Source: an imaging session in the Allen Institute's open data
# Inhibitory cells in visual cortex that follow the last half minute of running

This mouse was supposed to lick for water whenever a flashing picture changed. It caught 2 of 348 changes. It spent half the hour running instead, at a median 48 cm/s, and broke off four times to sit for several minutes. The failed task became a useful experiment: the same pictures reached the same 576 inhibitory neurons in two very different bodily states, almost free of licking and reward.

Most of these neurons followed the legs within seconds. But 29 cells, nearly all in a band around layer 2, kept a slower account. They faded as a run went on, stayed quiet when it ended, and came back over tens of seconds. For them, what the mouse had been doing mattered more than what it was doing. Rest also changed how the wider network handled vision. A picture now evoked three beats of activity, and a missing picture raised activity in deeper cells, where during running it lowered it.

## The circuit and the experiment

Inhibitory neurons are a minority in cortex, but they control when and how strongly the excitatory majority can fire. Other work divides them into families. Parvalbumin cells inhibit the cell bodies of their targets, and somatostatin cells the dendrites. VIP cells, common in the upper layers, mainly inhibit other inhibitory cells. Neurogliaform cells, prominent in layer 1, spread slow inhibition over their surroundings.

In this six-month-old male, all these families could express the calcium indicator jGCaMP8s, and the recording does not tell them apart. Every family name attached to a result below is therefore a guess. The cells lay in a 400 µm wide column of primary visual cortex, at eight depths from 40 to 308 µm, roughly from layer 1 to the bottom of layer 2/3. Each was sampled about 11 times a second. Activity is given as the percentage rise in a cell's fluorescence above its baseline, an indirect measure of firing. Comparisons of brightness also discount the detector's dark signal, and so come out roughly twice as large.

The head-fixed mouse saw five minutes of blank screen, an hour of pictures, five more blank minutes and a short repeated film. One of eight natural scenes appeared for 250 ms every 750 ms, repeating until another replaced it. On 215 occasions a flash was left out. Going by the session's place in the standard training sequence, these scenes were the mouse's second set, recently introduced but already seen.

## A band of cells recovers slowly from running

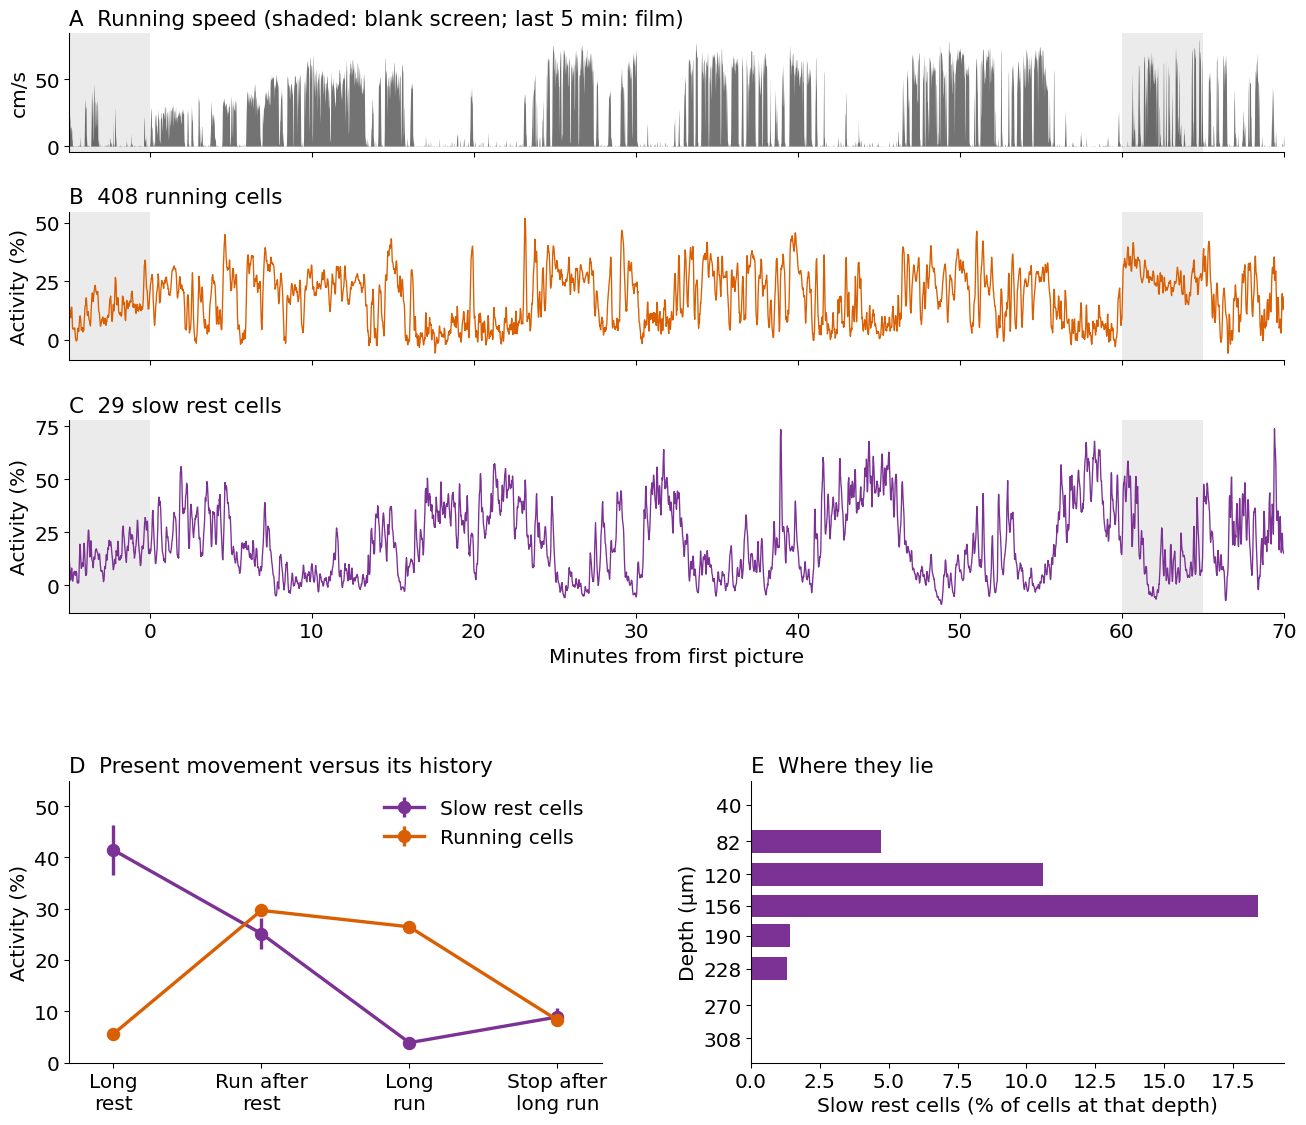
Running raised the activity of 408 of the 576 cells and lowered that of 48. The running cells cared mainly about the present. They averaged 6 to 8% when the mouse was still and 26 to 30% when it ran, whatever had come before.

The 29 slow rest cells averaged about 42% during a long rest and 4% during a long run. The transitions set them apart. When the mouse ran after resting, they were still at 25%. When it stopped after a long run, they were at only 9%. Of the 29, 28 were more active in a freshly running mouse than in a freshly stopped one, so movement as such was not what silenced them.

Their activity mirrored a fading average of past speed with a time constant of about 30 seconds, though anything from 15 to 45 seconds fitted about as well. The correlation with that average was −0.77, against −0.56 with present speed. At the start of the four long rests, they stood at 10% in the first three seconds, 21% after 12 to 20 seconds, and 41% in the second minute. The running cells had finished falling within about ten seconds.

Twenty-seven of the 29 lay between 82 and 156 µm deep, roughly layer 2 and its border with layer 1. At 156 µm they made up 18% of the inhibitory cells. They were all but absent from the 55 cells at 40 µm and the 128 cells at 270 µm and below. They were scattered among ordinary cells, yet fluctuated together. Beyond what running explained, their pairwise correlation was 0.46, compared with 0.21 among other cells at those depths.

The property was stable. Of 24 cells that qualified in the first half hour, 23 qualified again in the second, whereas a running record shifted in time never picked out more than three. Changes in focus or blood flow are unlikely to account for it. Between a fresh stop and a long rest these cells brightened by 55%, the mesh of fibres around them by 13%, and the typical other cell by 2%. Cells drifting into focus and cells drifting out of it behaved alike. The group is the end of a continuum, however: dozens of running cells also sagged with prolonged running.

The slow rest cells followed running history well on the final blank screen (correlation −0.72), so they did not need the pictures. They followed it weakly on the opening blank screen and during the film (about −0.35), when the mouse ran less. Running history may be standing in for arousal, which also takes time to subside after a run and was not measured here.

Bugeon and colleagues (Nature, 2022) found that particular molecular types prefer rest, including parvalbumin basket cells and some somatostatin, neurogliaform and VIP cells. They also found that rest-preferring types express more inhibitory receptors for acetylcholine. My guess is that the band seen here is one such type, suppressed by a modulator that builds up during running and wears off slowly. If so, the upper layers receive a different mixture of inhibition five seconds after a run than a minute after it, although the mouse is equally still at both times.

## Running strengthens the response, and a change adds a fixed amount

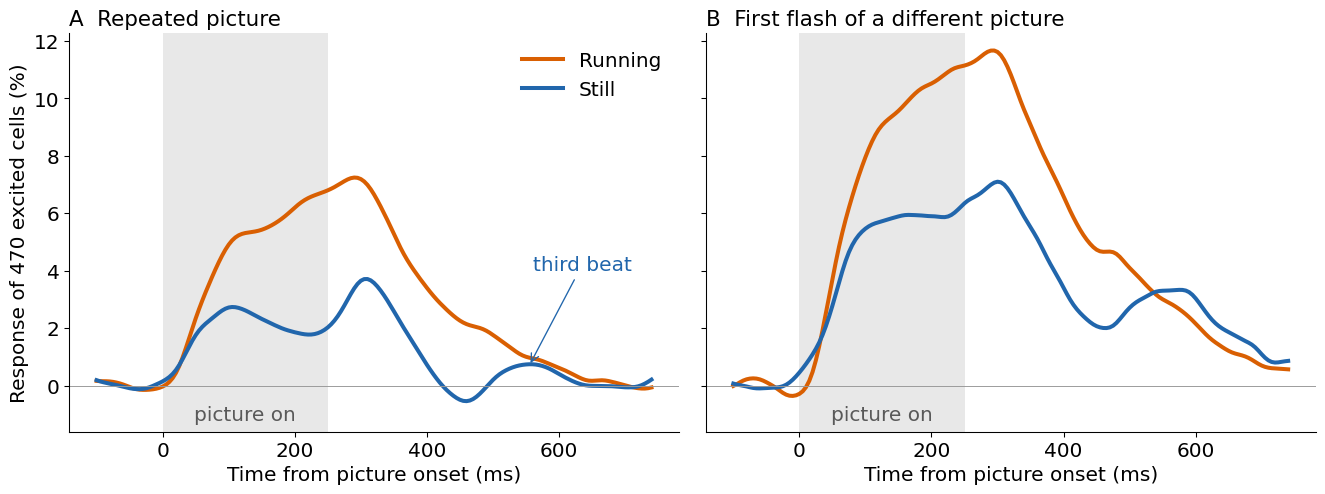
Activity began to rise within about 50 ms of a picture's appearance. Repeated pictures excited 470 cells, or 315 under a harsher allowance for stray light from surrounding fibres. Tuning was broad: 87% of the excited cells rose on average to all eight scenes, or two thirds under the harsher allowance.

As is well known for mouse visual cortex, running enlarged these responses, here from 2.2% to 5.7%. It worked like a switch. From a walk to more than 60 cm/s, the response stayed between 5.4 and 6.3%. The population's response to a single flash identified the scene 84% of the time during running and 51% during stillness, where chance is 12.5%. Acetylcholine is a possible contributor, since cholinergic axons in this area also signal running in an on-or-off way (Yogesh and Keller, eLife, 2024). In that study, however, stimulating the axons enlarged responses in layer 5 and not in layer 2/3.

The first flash of a different scene evoked more, even though the mouse did not report it: 9.7% during running and 5.6% during stillness. The extra amount was nearly the same in the two states, about 4 and 3.5 points, and it was gone by the second flash. Running thus more than doubled the response to repetition while barely altering the bonus for change. The likely source of that bonus is a fresh set of excitatory inputs that have not yet adapted.

Adaptation over the hour was slight by comparison. During running, the response to repeats went from 5.9% in the first quarter hour to 5.3% in the last, a difference small enough to come from shifting focus.

## In the still mouse, one picture evokes three beats

Stillness changed the shape of the response as well as its size. During running, activity rose for the length of the picture and then decayed smoothly. During stillness it peaked at about 95, 305 and 555 ms, or roughly four beats a second. The first two peaks could be responses to the picture's appearance and disappearance. The third came 300 ms after the screen had gone blank, following a dip below the starting level.

The third beat was small, about 1% from dip to crest, but detectable in 125 cells during stillness against a handful during running. It appeared at every depth and throughout the surrounding mesh of fibres, which marks it as a network event. With the harsher allowance for stray light, 59 of the still-state cases remained. It persisted when the wheel was entirely motionless, and it was already present within three seconds of a stop. It therefore belongs to the fast change of state, well ahead of the slow rest cells' recovery. The resting network showed no comparable rhythm on the blank screen.

Visual stimuli are known to set off oscillations near 5 Hz in this area, and these strengthen with familiarity (Gao, Lim and Chubykin, Journal of Neuroscience, 2021). The third beat may be a brief example: a rebound after a pause, in cortex or in its loop with the thalamus. The picture's 250 ms duration matches one cycle and may help to start it. The beat was no simple product of repetition, though. It was at least as large after a changed scene as after a repeated one, and two of the eight scenes barely evoked it.

## A missing picture reaches deeper during rest

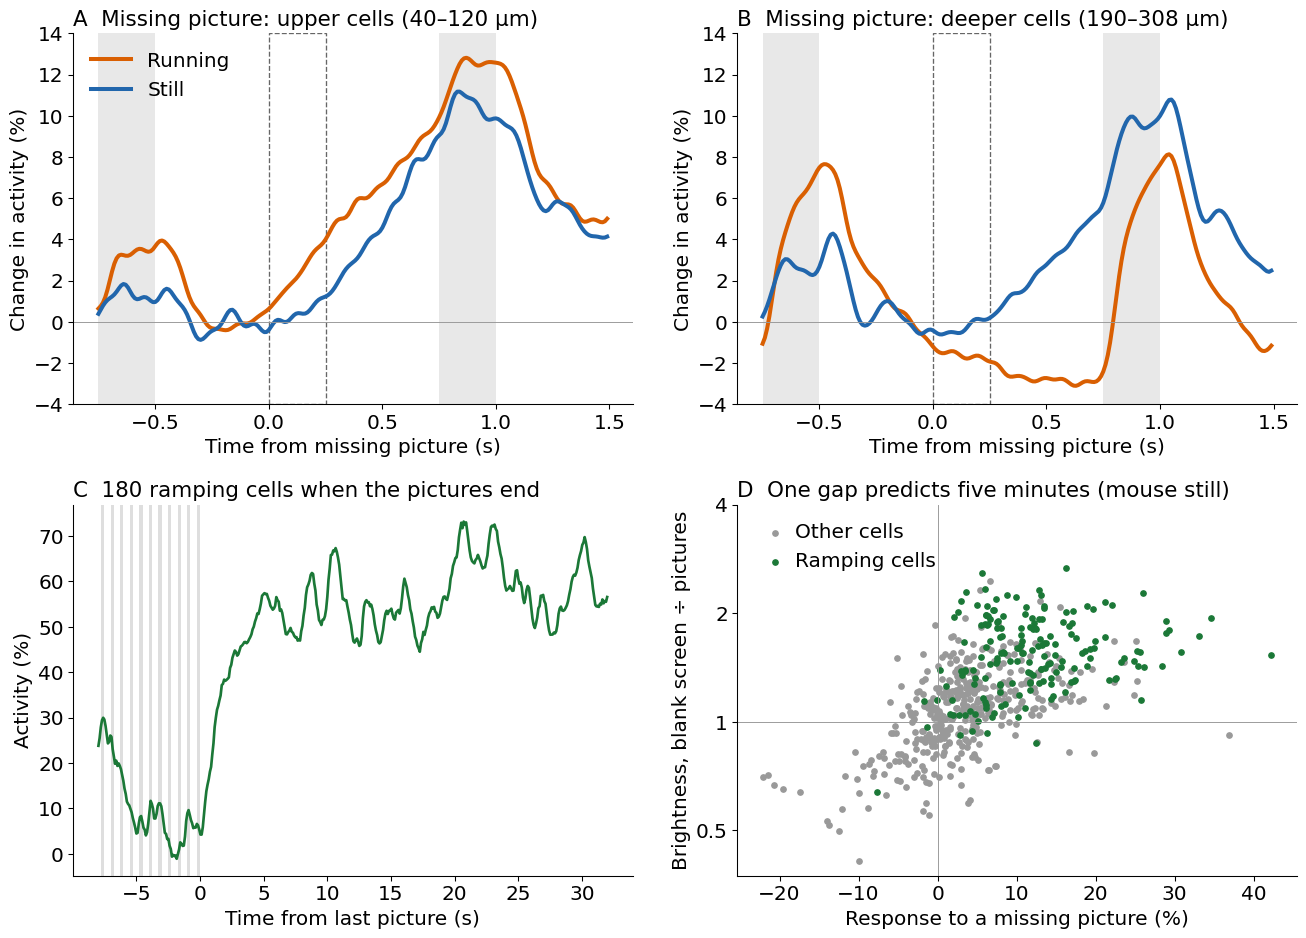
When a flash was omitted during running, 180 cells ramped upward through the gap, gaining 16% on average. Most were near the surface. At 82 µm two thirds of all cells ramped, and at 190 µm one tenth did.

The upper cells, at 40 to 120 µm, responded much the same in both states. Of 225, 124 rose during running and 123 during stillness. The deeper cells, at 190 to 308 µm, depended on state. During running their mean activity fell by 2.9% through the gap, and only 40 of 275 rose. During stillness it climbed by 4.5%, and 102 rose. The fibres around them rose too, and the harsher allowance for stray light cut that climb to 1.7%, with about 80 cells still rising. Across the column, 27 cells reversed from a reliable fall during running to a reliable rise during stillness. One did the opposite.

Movement does not explain the rises. The running mouse tended to slow after an omission, but the ramp was just as large on the 25 occasions when it did not. The deep rise was, if anything, larger (6.8%) when the wheel showed no twitch at all.

The upper ramp resembles that of VIP cells viewing familiar scenes (Garrett and colleagues, eLife, 2020). The deep reversal suggests that a flash has different net effects in the two states. During running it mainly excites deeper inhibitory cells, so their calcium drains away when a flash is missed. During rest it excites them briefly and then leaves the network depressed, so a missed flash allows recovery. This is an interpretation, but it fits their behaviour on the blank screens. There the typical deeper cell was 10 to 16% brighter than with pictures if the mouse was still, and 6 to 11% dimmer if it ran.

## The ramp is mostly a return to the blank-screen level

A response to a missing picture invites the reading that cortex has predicted the picture and is signalling an error. Three observations favour something simpler.

First, during running the ramp began about 0.2 seconds before the picture was due. That could be anticipation, but no error had yet occurred. Second, when the pictures ended for good, the ramping cells kept climbing for about five seconds, from 6% to 57%. In the fifth blank minute, long after any expectation of the next flash should have lapsed, they averaged 32% while the mouse was still, against 8% during rests with pictures. Third, they were already elevated on the opening blank screen, before the day's first picture. With the mouse still, the typical ramping cell was 1.38 times as bright on the opening blank screen as during the nearest stretch of pictures, and 1.55 times as bright on the final one.

Across all cells, the average response to a missing flash predicted how much the cell gained or lost over minutes of blank screen. The rank correlation was 0.61 for the opening period and 0.62 for the final one. The film, which had no gaps, kept the ramping cells at least as low as the flashes did.

These cells therefore seem to be active by default and held down by patterned input, perhaps through picture-driven somatostatin cells. An omission releases them for a moment. Nitzan and Buzsáki (Science Advances, 2025) likewise found that spiking in visual cortex ramps through omissions without marking the expected moment. One detail leaves room for a timed signal here: the ramp steepened after the picture was due, from about 12% to 23% per second. The fading of the previous flash's effects could also produce that.

## Without pictures, running matters much less

The large average effect of running depended on visual input. The median cell was 23 to 25% brighter during running than during stillness while pictures flashed, and 16% brighter during the film. On the opening blank screen, which held under a minute of steady running, the difference was 8%. On the final one it was −4%, although about a fifth of the cells remained clearly brighter during running and a third were clearly dimmer.

The gap closed mainly because the still state came up. Removing the pictures made the median cell 13 to 19% brighter in the still mouse, and changed it by 6% or less in the running mouse. In a resting animal, then, a stream of pictures lowered the average activity of these inhibitory cells, even though each flash briefly excited most of them.

The resting cells also moved together more while pictures flashed. Their second-to-second fluctuations had a mean pairwise correlation of 0.26 with pictures and 0.11 to 0.13 without, or 0.15 and 0.06 under the harsher allowance for stray light. Which pairs moved together was at least partly preserved: the pattern on the two blank screens matched the pattern during pictures with correlations of 0.32 and 0.53. The blank rests were too brief to show how much really differed, since their own halves matched each other no better.

One explanation is that running protects the circuit from a depression that trails each flash. Another is that monotonous flashing lulls a sitting mouse, while a blank screen leaves it alert. No pupil measurements were available to separate the two, and the stops on the final blank screen were short.

## Cells that go their own way

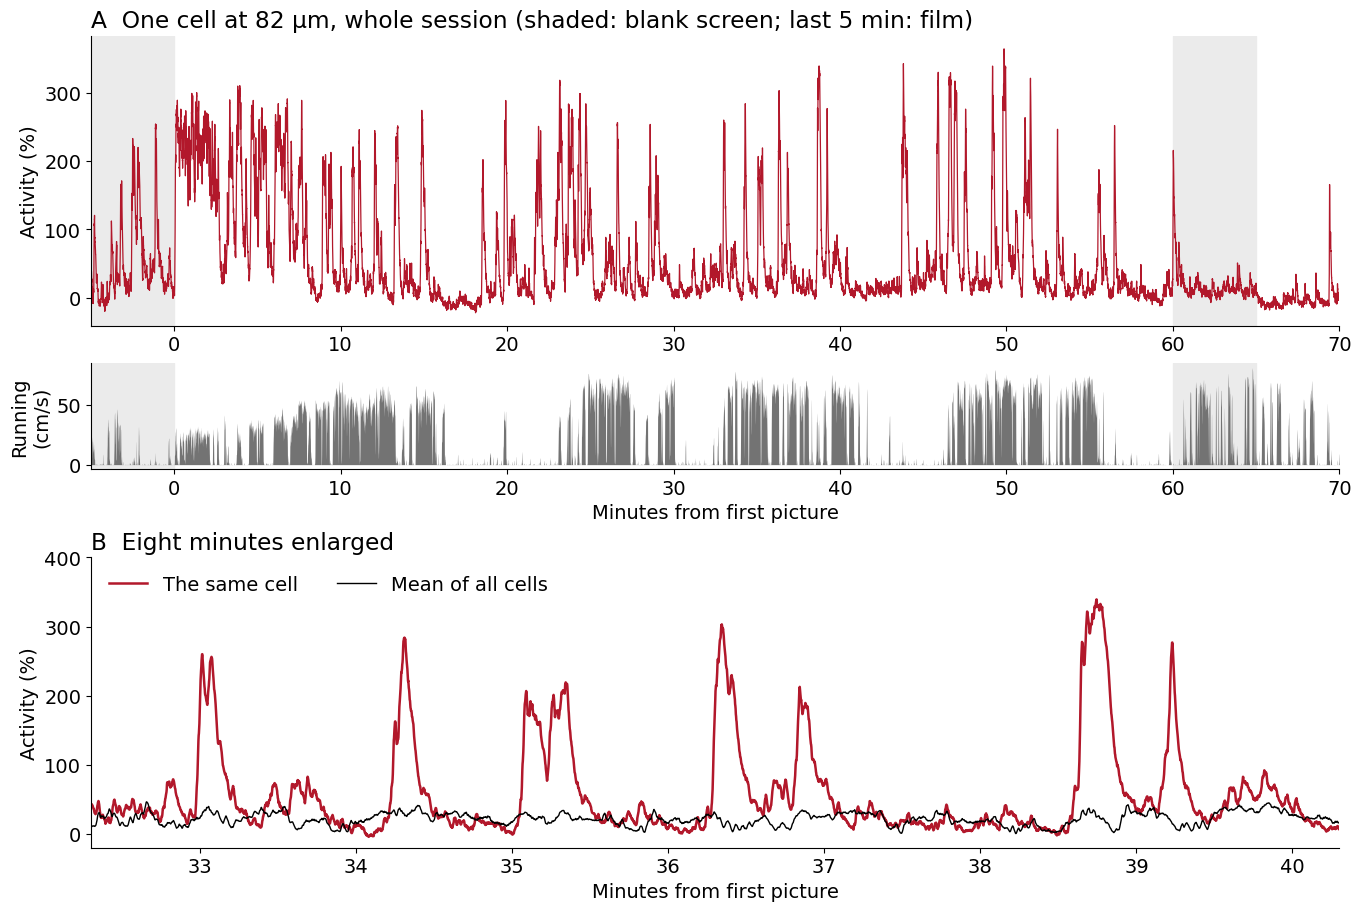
One cell at 82 µm alternated between low activity and very large episodes. It produced 57 of them, with a median length of 13 seconds and a median peak of 250%. They began during running (37) and outside it (20), were not tied to picture changes, and had already appeared on the opening blank screen. The cell's correlation with running was only 0.08. Its nearest neighbour was uncorrelated with it, although a few cells up to 300 µm away partly shared its time course.

The episodes were not random, though. The longest, over two and a half minutes, began as the pictures and a few free drops of water arrived. The cell spent 86% of the first eight minutes of pictures in its high state, against 21% of the remainder, and episodes tended to start when the whole population was unusually active.

Neurogliaform cells can integrate input and then fire a self-sustaining barrage (Suzuki, Tang and Bekkers, Frontiers in Cellular Neuroscience, 2014). These episodes could be a natural instance. Their timing and the distant partners suggest that a shared input, perhaps related to arousal, at least helps to trigger them, and calcium alone cannot prove sustained spiking.

Ten other cells were clearly suppressed during each flash, or several dozen, at all depths, under the harsher allowance for stray light. The clearest cases lay at 156 µm or deeper, and eight were strongly driven by running. A flash only dented that drive, taking about 6 points off an activity of some 70%.

## How far this goes

These are measurements from one column in one mouse that was not doing its task. The focal plane drifted by 8 to 12 µm, and about two thirds of the cells brightened or dimmed more than 1.5-fold over the hour, so the session says little about lasting changes in single cells. The state effects are firmer, because they recurred as running and rest alternated. They show inhibitory activity in this column being set on at least three time scales: the fraction of a second since the last picture, the few seconds in which running switches the network, and the half minute over which one band of cells recovers.

